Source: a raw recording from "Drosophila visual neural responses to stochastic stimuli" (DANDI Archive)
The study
The authors manipulate single cell types in the fly's motion-detection circuit, mainly through ion channel expression, and ask how input timing sets the speed tuning of the direction-selective cells T4 (light edges) and T5 (dark edges). The amacrine cell CT1 is one inhibitory input to T4.

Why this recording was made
It is one of many across manipulated and control flies. This living female expresses tetanus toxin in CT1 to block its synapses (T4T5_GC6f_CT1_TNT). T4 and T5 in the optic lobe carry GCaMP6f, brighter when calcium rises (930 nm excitation). Left: fluorescence, fixed contrast. Right: dF/F against each pixel's 25th percentile in this clip, black -24.9% to white +185.1%. The clip covers 0-59.69 s, the first 780 of 12,762 raw frames; four are averaged per frame (about 0.31 s), so faster events are blurred. Timing assumes 13 Hz; the series header says 3 Hz, taken as an error. Smoothing is 1 px; scale is unknown. Visual stimuli were used in the session, but their content and times here are not stored. Prior motion correction can leave black margins and jumps; stripes or uniform flicker are probably stray stimulus light. Bleaching is uncorrected. No structures are labelled. The clip was not chosen for its content.

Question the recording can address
With CT1 output blocked, does T4/T5 calcium signal change during this minute, and if so where and when?

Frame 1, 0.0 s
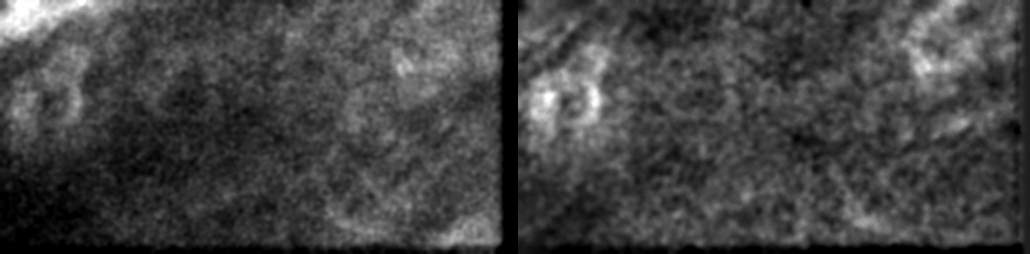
T4 and T5 neurons compute the direction of local motion, T4 for moving light edges and T5 for dark ones. T4 dendrites in the medulla and T5 dendrites in the lobula compare inputs from neighbouring points of the visual field that arrive with different delays, and their axons send the result to the lobula plate. In other work, CT1 gives GABAergic input to the null side of both T4 and T5 dendrites (PMC7069908, PMC7655108), where it should oppose non-preferred motion. Here tetanus toxin should cleave synaptobrevin and stop CT1's vesicle release. T4 would keep the null-side inhibition from Mi4 and C3, whereas T5 would lose the only GABAergic input mapped to that side. The toxin's effect itself needs control flies to judge.

The T4/T5 population starts bright. GCaMP6f is about a third above each pixel's later low level across most of the tissue, including the brightest strip in the corner, and far higher in a ring-like group at one edge and a patch at the opposite side. The field-wide part grows with tissue brightness, as calcium or bleaching would make it. The ring could be cytoplasm around GCaMP-poor nuclei, or neurites around an unlabelled profile such as a trachea. Recent activity is plausible, but the fibres match their usual pattern unusually poorly here, so displacement could mimic it.

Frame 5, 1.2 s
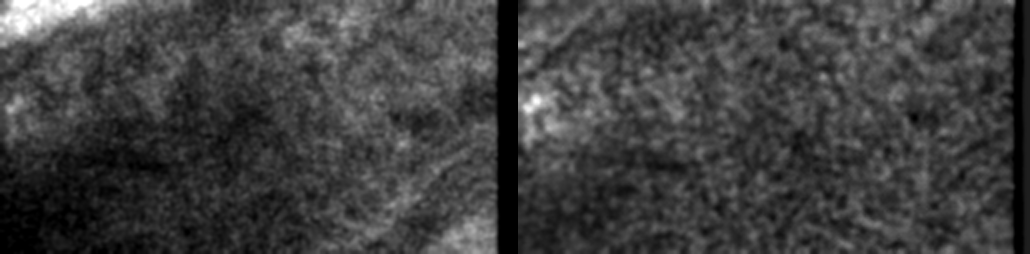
The T4/T5 tissue stays bright across the field for this first second, while the two strongest groups fall. The field as a whole rises to about 43% above its later low level at 0.3 s and is still about 31% above it at 1.2 s. The ring dims and loses its outline by 0.6 s, and the opposite patch fades over the same period. GCaMP6f usually decays within a few hundred milliseconds once calcium is cleared, so this speed would fit the end of activity that began before the clip.

However, the margin shifts after the first frame and the fibres settle into their usual pattern, so the brain has probably moved, perhaps in depth, and could have carried both groups out of the plane. A thin neurite at the foot of the fibre-like processes is bright at 0.3 s and gone by 0.6 s.

The ring's outer flank brightens again to a compact spot by 0.9 s, which persists at 1.2 s while the field dims. It could be a local calcium rise in one or a few neurites, or a bright profile entering the plane. Nothing here yet bears on the loss of CT1 output.

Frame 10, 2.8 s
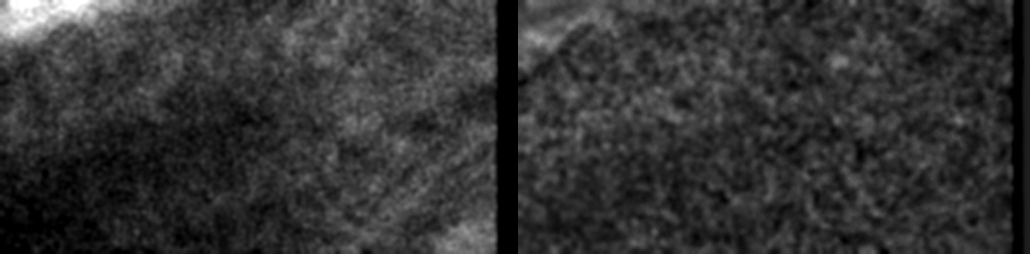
One T4/T5 neurite, or a few neighbours, undergoes a brief local calcium rise, the clearest activity-like event so far. By 1.5 s GCaMP6f brightens along a thin oblique process between the bright corner strip and the dim central tissue, with a second arm forming a V. The signal broadens into a patch by 1.8 s, weakens by 2.2 s, and is nearly gone by 2.8 s. A rise within about one averaged frame followed by decay over roughly a second fits calcium entry and clearance, probably after synaptic depolarization opens calcium channels.

The surrounding fibres and bright strip stay nearly in place, so displacement explains this less easily than the opening changes, though a small depth shift remains possible. The earlier flank spot has already weakened by 1.5 s. Its fading before the V peaks could reflect activity at successive retinotopic positions, but two events cannot show that. Neither a visual trigger nor an effect of blocking CT1 can be inferred.

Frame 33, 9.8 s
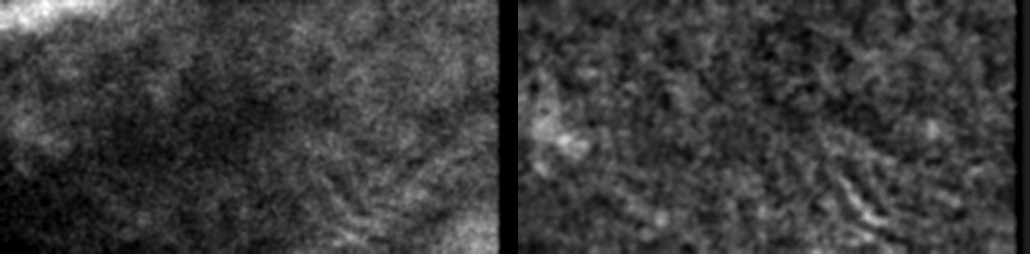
The T4/T5 tissue undergoes three different changes. GCaMP6f signal across the field falls to about 10% above its low level by 5.2 s. At that moment rounded profiles beside the bright strip and a patch at the tissue's edge brighten, but the strip's border brightens beside a dark line and the fibres match their usual pattern poorly, so displacement is the likely cause.

At 6.5-6.8 s the opening ring returns at the same site, and most of it is lost by 7.1 s. Now the margin holds and the fibres keep their pattern, so movement explains this less well. A second burst of calcium entry into the same profiles is a fair candidate, which also makes the opening ring more plausible as activity.

At 8.6 s the whole field steps from about 15% to 25% within one averaged frame, reaching 29% at 9.8 s. Dim and bright tissue gain nearly the same amount of light, as stray light from a brightening visual stimulus would add; calcium should add more where there is more GCaMP6f. Curved fibres also sharpen by 9.8 s as the tissue slides sideways, while an edge patch near the ring brightens. No effect of CT1 block can be read here.

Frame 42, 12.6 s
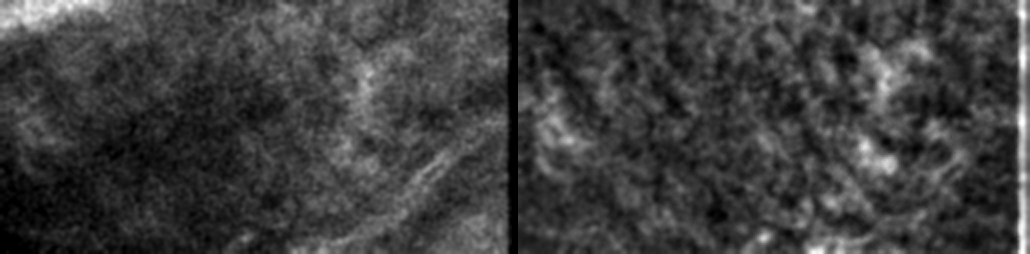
One local T4/T5 signal persists while the whole field stays bright. The field remains about 26-34% above its low level, still with nearly the same gain in dim and bright tissue, so stray stimulus light probably supplies much of it. On top of this, GCaMP6f in the edge patch stays raised from 9.8 s to 12.6 s, strongest at 11.1-12.3 s. The patch keeps its place on the tissue while the tissue slides back and forth, so it is not made by that sliding. Since GCaMP6f decays within a few hundred milliseconds, about three seconds of signal would need continued or repeated calcium entry, although a bright profile resting in the plane would look the same.

On the opposite side, the curved fibres seen at 9.8 s blur away by 10.8 s and a bundle of parallel neurites, probably axons, sharpens from 11.7 s. Beside it, a curved process faint at 11.1 s brightens by 12.3 s, with a compact patch below it. Their rise over about a second could be activity, but the sharpening bundle and the large sideways shift at 12.6 s also allow neurites entering focus. Neither reading isolates an effect of CT1 block.

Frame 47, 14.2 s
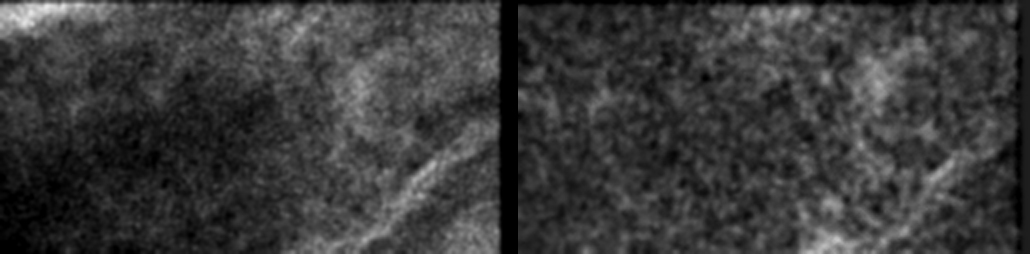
The T4/T5 signals beside the axon-like bundle spread before they fall. The curved process broadens into a large patch by 13.2 s, and a second patch at the foot of the bundle brightens with it. The field as a whole reaches about 40% above its low level at 13.5 s, the highest since the opening second, then drops to 29% at 13.8 s and 25% at 14.2 s. Calcium entering many neighbouring neurites could do this, but the tissue lies far to one side of its usual position from 12.6 to 13.5 s, and the spread ends as it jumps back, so refocusing may contribute much of it.

The edge patch on the other side weakens from 12.9 s and is gone by 13.8 s. Its decline begins before the jump, which fits calcium clearance, although the final loss coincides with the jump.

The axon-like bundle blurs at 13.5 s as curved fibres like those at 9.8 s appear beside it, then sharpens by 14.2 s. The compact patch near the bundle fades, while the curved process remains as a dimmer, rounded group and the foot patch stays bright. Movement and activity cannot be separated here, and nothing can be assigned to CT1 block.

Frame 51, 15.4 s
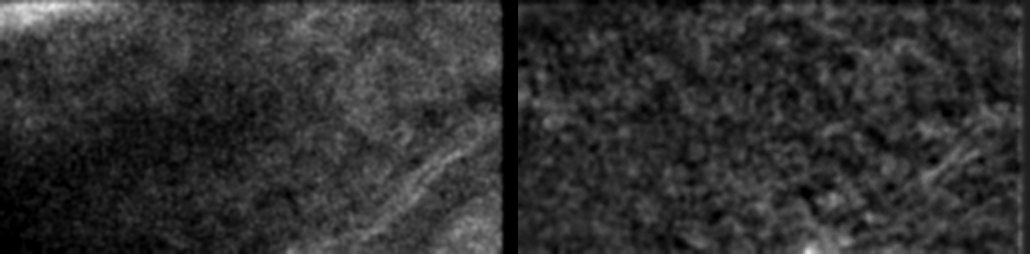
The T4/T5 population settles toward its low calcium level, with most of this second's changes still explained by small tissue shifts. At 14.5 s a thin, long neurite stands out along the border of the dim central tissue, then is lost by 14.8 s. A brief calcium rise along one neurite could look like this, but GCaMP6f would probably leave some decaying signal. The bright corner strip widens and narrows in the same two frames, so a neurite passing through focus fits better.

The axon-like bundle resolves into two parallel strands by 15.4 s, probably neighbouring neurites at a slightly different depth. The rounded profiles beside it fade toward baseline over about a second, which calcium clearance or defocus could explain. Only the edge patch at the bundle's foot stays clearly raised: its core brightens by 14.5-14.8 s, then shrinks to a spot. That could be local calcium entry and clearance, but the patch is cut off by the field edge. Nothing here shows an effect of CT1 block.

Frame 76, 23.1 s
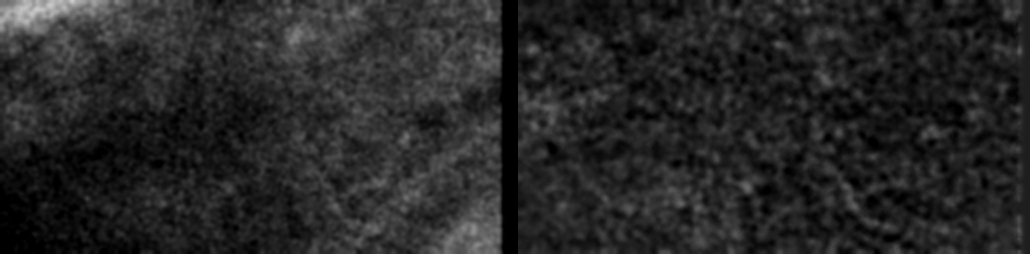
The T4/T5 population settles slowly and shows almost no local activity: signal across the field falls from about 15% to 2% above its low level over these eight seconds, with no lasting rise shared across the tissue. The edge patch at the foot of the axon-like bundle is gone by 16.6 s and does not return, so clearance or defocus remains open for it.

The bundle loses its two strands and blurs into one band by 17.8 s. Curved fibres emerge beside it at 19.1 s, are sharpest at 20.6 s, nearly vanish at 21.8 s and partly return at 23.1 s, probably because the brain moves slightly between two neighbouring depths. A compact profile above the bundle is brightest at 16.6 and 20.6 s, when the margin also shifts, so displacement fits it better than repeated calcium entry. The few other spots, one near the tissue's edge at 19.1 s and one near the bundle's upper end at 22.2 s, last about one averaged frame each; brief calcium entry is possible, but they are weak.

The quiet does not show that losing CT1 output is harmless: dF/F hides a steadily raised baseline, and what the fly saw here is not recorded.

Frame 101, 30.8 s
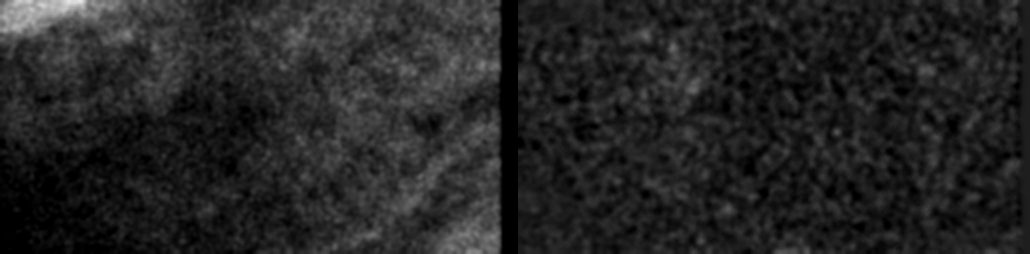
The T4/T5 population stays near its low calcium level, with several local signals that differ in how closely they follow movement. At 24.9 s curved fibres at the foot of the axon-like bundle brighten for one frame, and at 25.8-26.2 s a rounded patch rises near the bundle's upper end. The fibre pattern is least stable over these two seconds, so refocusing is the likelier cause of both.

From 28.0 to 28.9 s a curved neurite with a hooked end stands out beside the bundle, and at 28.3 s GCaMP6f rises in a rounded group of profiles beside the bright corner strip. A diffuse patch follows next to the neurite at 28.9 s, and all are gone by 29.2 s. The rest of the anatomy keeps its usual pattern at 28.3 s, so brief calcium entry into these neurites is as good an explanation as a small depth shift.

At 30.5 s another weak cluster rises between the strip and the dim central tissue, and is fading by 30.8 s. The sequence could be activity in separate retinotopic groups, especially if the fly was shown motion, but none of it isolates an effect of CT1 block.

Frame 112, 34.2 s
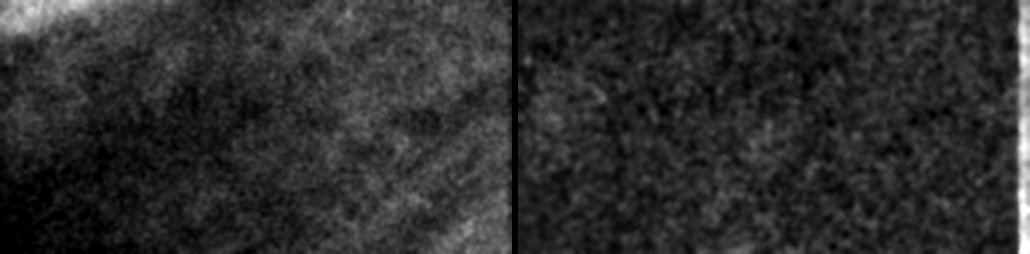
The T4/T5 population stays mostly near its low calcium level, with two brief local signals that appear one after the other. At 31.4 s GCaMP6f rises in scattered profiles between the dim central tissue and the axon-like bundle. By 32.0 s these have faded, while a two-part cluster beside the bright corner strip brightens clearly; it is still visible at 32.3 s and mostly gone by 32.6 s.

This cluster lies farther along the strip than the rounded group of 28.3 s, close to the upper arm of the early V-shaped neurite, so it is probably a different set of profiles. It rises while the surrounding anatomy matches its usual pattern about as well as at any time in the clip, so a depth shift explains it poorly. A short burst of calcium entry into a few neurites is the better candidate.

By 34.2 s the bundle spreads into several parallel strands as the brain shifts sideways; the bright dF/F border is that shift, not calcium. The field also rises slightly, from near zero to about 7%, which could be stray light or a weak shared signal. Neither local signal can be tied to a stimulus or to CT1 block.

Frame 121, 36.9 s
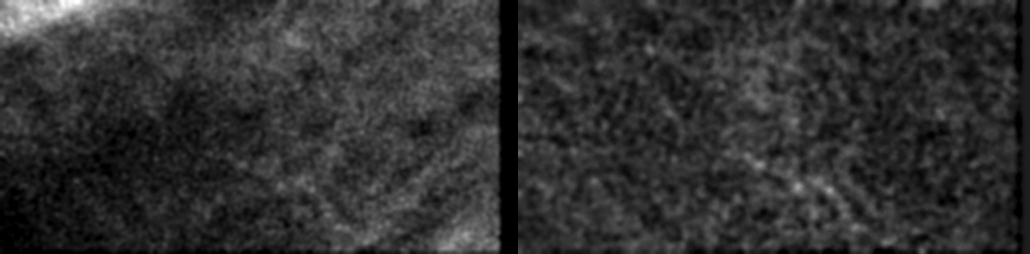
The T4/T5 tissue shifts back sideways and probably in depth, while its signal across the field rises gently to about 9-13%. At 35.1 s two parallel curved fibres brighten just as the margin jumps. They run beside the path of the hooked neurite but closer to the dim central tissue, so they are probably different neurites. They are lost by 35.7 s. At 36.9 s the hooked neurite itself partly returns as a fainter, beaded line, when the margin widens again. Neurites crossing the focal plane would fit the timing, although a calcium rise along them could add to the contrast.

At 36.0 s the border of the bright corner strip and the profiles beside it seem to brighten, but the fibres match their neighbours in time unusually poorly and little remains once the sideways shift is allowed for. Displacement explains this one best.

The gentle field-wide rise is shared by most of the tissue and outlasts the jump. It could be stray stimulus light or weak shared T4/T5 activity. Neither reading reveals an effect of CT1 block.

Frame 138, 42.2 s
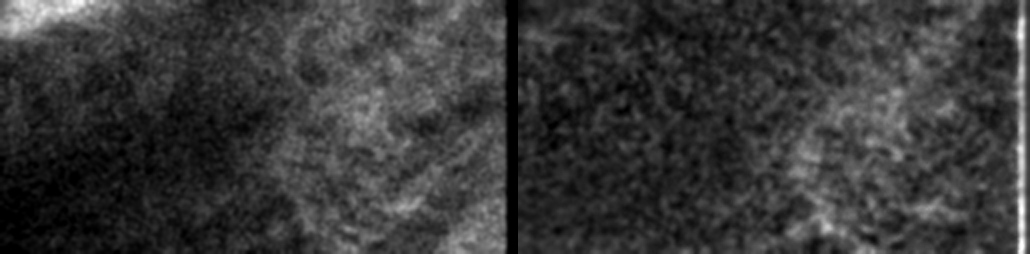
The T4/T5 population becomes much more active locally, in short bursts that move across the tissue while the field sits about 10-16% above its low level. At 38.5 s GCaMP6f rises for one averaged frame in a broad band beside the dim central tissue, with the hooked neurite and several bright spots inside it, and it is gone by 38.8 s. At 39.4 s a compact swelling with a short tail brightens above the axon-like bundle, perhaps a varicosity, and fades by 40.3 s.

At 40.9 s another patch appears along the upper border of the central tissue. By 41.5 s it has been replaced by compact cores beside the bundle, the hooked neurite and a short, bright process, and by 42.2 s the signal spans a wide arc. Activity passing between neighbouring retinotopic positions would give such a sequence. In two control flies of this dataset, T4/T5 groups likewise light up for a frame or two and then hand over to neighbours.

The margin moves a little during the sequence, and sharpening fibres keep a depth shift possible. But the inactive tissue largely keeps its pattern, so calcium entry is at least as good an explanation. Neither the timing nor the strength shows an effect of CT1 block.

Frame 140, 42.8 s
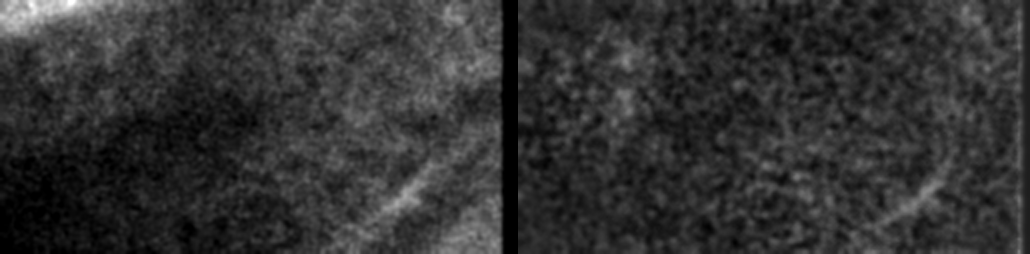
The broad arc of raised GCaMP6f beside the T4/T5 axon-like bundle breaks up within about half a second. It does not simply dim in place. By 42.5 s its upper part is near baseline, while signal remains or newly appears in a wedge of branching, fibre-like profiles closer to the dim central tissue. By 42.8 s the wedge has nearly gone and one long strand of the bundle is bright. Activity passing between retinotopic neighbours, and then along axons in the bundle, could produce this. So could different neurites crossing the focal plane, because the margin moves back at the same time. The inactive tissue keeps its pattern, which makes a large change of depth less likely but does not exclude a small one.

A rounded group beside the bright corner strip, at nearly the same distance along the strip as at 28.3 s but deeper in the tissue, rises at 42.5 s as the arc falls, and is weaker but still visible at 42.8 s. A small calcium rise there is possible, though the same shift could reveal it. CT1 block remains untested by these changes.

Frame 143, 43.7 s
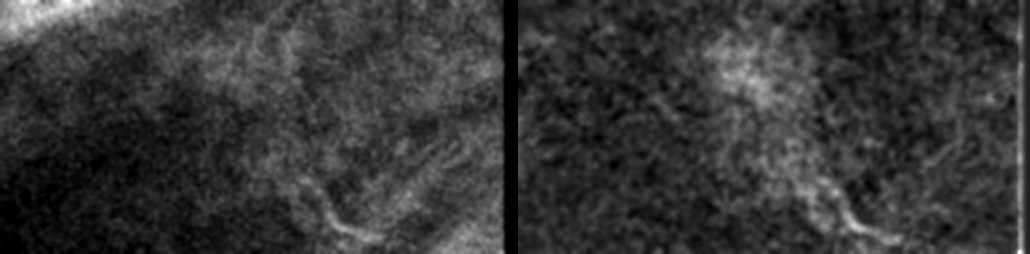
A broad band of T4/T5 tissue along the border of the dim central region brightens next, over about 0.3 s. The rounded group beside the bright corner strip fades into the background by 43.1 s, while a diffuse patch brightens near the upper end of the axon-like bundle. That patch weakens at 43.4 s as the border tissue begins to rise. By 43.7 s the border signal is strong, and it runs down to the hooked neurite, which emerges faintly at 43.4 s and then sharpens.

The margin barely moves between 43.4 and 43.7 s, and the inactive tissue keeps its usual pattern. Shared calcium entry into fine T4/T5 processes, which would give the band its diffuse texture, is therefore a strong candidate. The band runs across the tissue much as a column of retinotopic neighbours might, and its shift from the earlier patch could be activity passing between visual positions. A tilted neuropil moving through the plane could look similar, and the finer strands of the bundle at 43.7 s keep a small refocus possible. CT1 block cannot be assessed from this.

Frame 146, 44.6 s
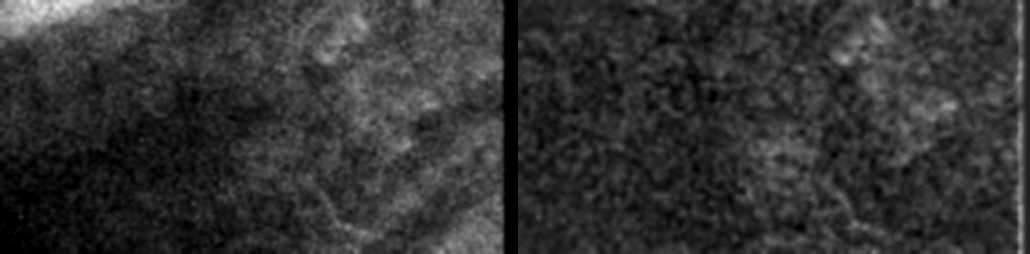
The T4/T5 tissue loses most of the broad band of raised GCaMP6f signal within about 0.3 s, and the hooked neurite fades with it at 44.0 s. GCaMP6f could decay substantially in that time, and a small movement of the focal plane off both structures would look the same. The neurite then returns as a thinner line by 44.6 s, while only a weak diffuse patch remains beside it and the upper band stays flat. Band and neurite are therefore separable, so refocusing on the neurite's depth alone does not explain the band.

Meanwhile new profiles rise above the axon-like bundle: a compact spot and scattered patches at 44.3 s, then a short, curved cluster around the spot by 44.6 s. These could be varicosities or fine branches admitting calcium, or bright neurites entering focus. The margin holds steady and the inactive tissue largely keeps its pattern, which favours local calcium entry slightly, though changing fibres keep a small depth movement possible. CT1 block still cannot be assessed.

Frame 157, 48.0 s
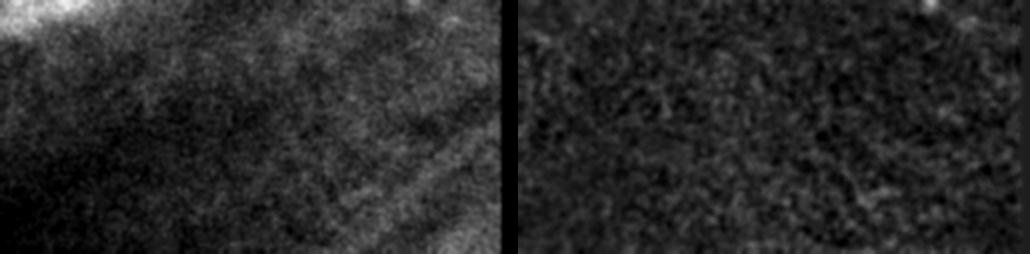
One or a few T4/T5 neurites above the axon-like bundle give one of the strongest local GCaMP6f signals of the clip. A beaded process ending in a bright swelling, absent at 45.5 s, appears at 45.8 s, stays as bright at 46.2 s and is mostly gone by 46.5 s. The swelling sits exactly where the compact spot flashed at 39.4 s, so the same varicosity has brightened twice. Calcium entering varicosities along one branch could look like this, with the terminal swelling most active. The bundle beside it stays recognisable and the margin moves only slightly, so sideways movement does not explain it, but a bright branch crossing the focal plane is still possible.

Just before this, the rounded group beside the strip brightens at the place it used at 42.5 s. It grows from 45.2 s to a sharper peak of two spots at 45.5 s and fades by 46.2 s, without the hooked neurite. This is a smooth rise and fall over about a second, as expected for calcium.

By 48.0 s most T4/T5 tissue is near baseline, and the field has fallen from about 18% to 2%. Without stimulus times and matched controls, none of this can be assigned to CT1 block.

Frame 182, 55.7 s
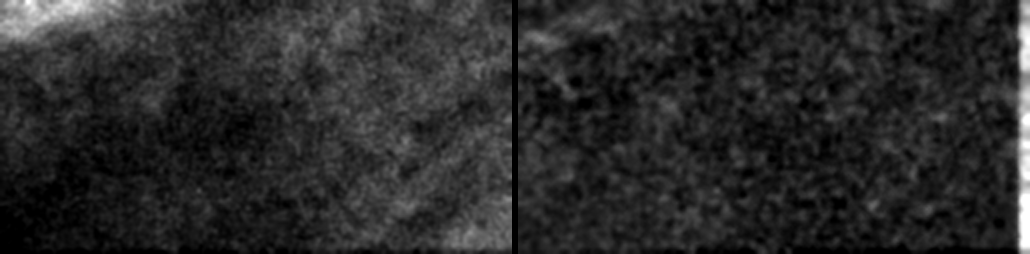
One more local burst occurs in the T4/T5 tissue before it falls to its lowest signal of the clip. At 48.9 s GCaMP6f rises beside the axon-like bundle in a diffuse patch, compact cores and a short process, at the same places as the cores and process of 41.5 s, and all are gone by 49.2 s. The return of the same set at once could be renewed calcium entry into one retinotopic neighbourhood, or a return to the same depth.

At 50.5 s GCaMP6f rises weakly in two diffuse patches, one between the bright corner strip and the bundle, the other flanking the dim central tissue. Both are near baseline by 51.7 s, and the first faintly returns at 53.2-53.5 s. Small calcium rises could do this, but both returns accompany margin shifts, so displacement is at least as likely. Signal across the field bottoms out at 51-53 s and stays near zero to the end of the interval.

The bundle shows clear strands at 51.7 s, then blurs by 55.7 s as streaks appear along the strip's border, suggesting a new depth or tilt. The strong dF/F edge is tissue shifting into the margin, not calcium. Nothing here tests CT1 block.

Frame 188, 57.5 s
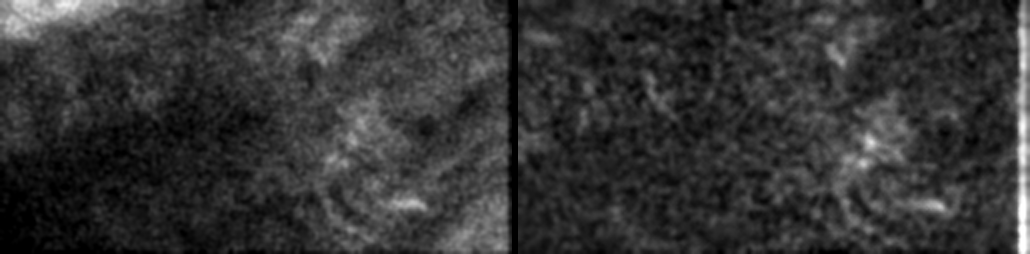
The T4/T5 population first returns to its usual position at low calcium, then several separate groups brighten within about 0.6 s as the whole field rises from near zero to about 13%. The margin moves back by 56.3 s and then drifts only slightly. A weak patch near the upper end of the axon-like bundle rises at 56.6 s and is lost at 56.9 s. At 57.2 s scattered profiles brighten from the tissue's edge along the bright corner strip. By 57.5 s they are fading, while GCaMP6f rises strongly beside the bundle in a diffuse patch with two compact cores, a short bright process and curved fibres, and the upper patch returns.

This bundle-side set is the one seen at 41.5 and 48.9 s, so the same neurites brighten together for the third time. Calcium entry into a few neighbouring T4/T5 cells sharing retinotopic input would do this. So would a repeated return to one depth, since fibres at the bundle's foot sharpen too. The step from profiles by the strip to the bundle side within a frame could be activity passing across the tissue. The field-wide rise could be stray stimulus light or weak shared activity. CT1 block remains untested.

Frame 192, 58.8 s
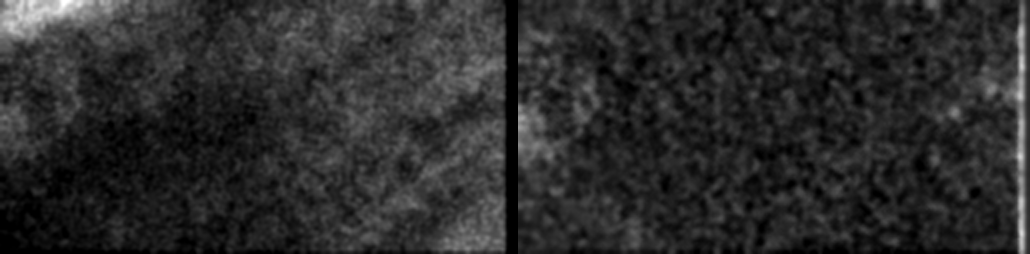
The T4/T5 signals beside the axon-like bundle disappear almost as fast as they appeared, with one partial return. The diffuse patch, its cores, the short process and the curved fibres all weaken by 57.8 s, return together faintly at 58.2 s and are gone by 58.5 s. The whole field dips and returns in step, from about 13% to 6%, back to 12% and down to 6%. A small oscillation in depth or renewed shared input could bring the set back together, and a flicker in stray light could lift the field, so the paired return does not decide between calcium and refocusing.

The opening ring's site becomes active again. At 58.2 s a compact, elongated group rises where the ring's inner side was, and is near baseline at 58.5 s. By 58.8 s GCaMP6f rises at the ring's outer, lower side at the tissue's edge, while the bundle side stays flat. The same profiles brightened at 6.5-6.8 s with little movement, so repeated local calcium entry is a fair reading, though a change of tilt would also fit. CT1 block remains untested.

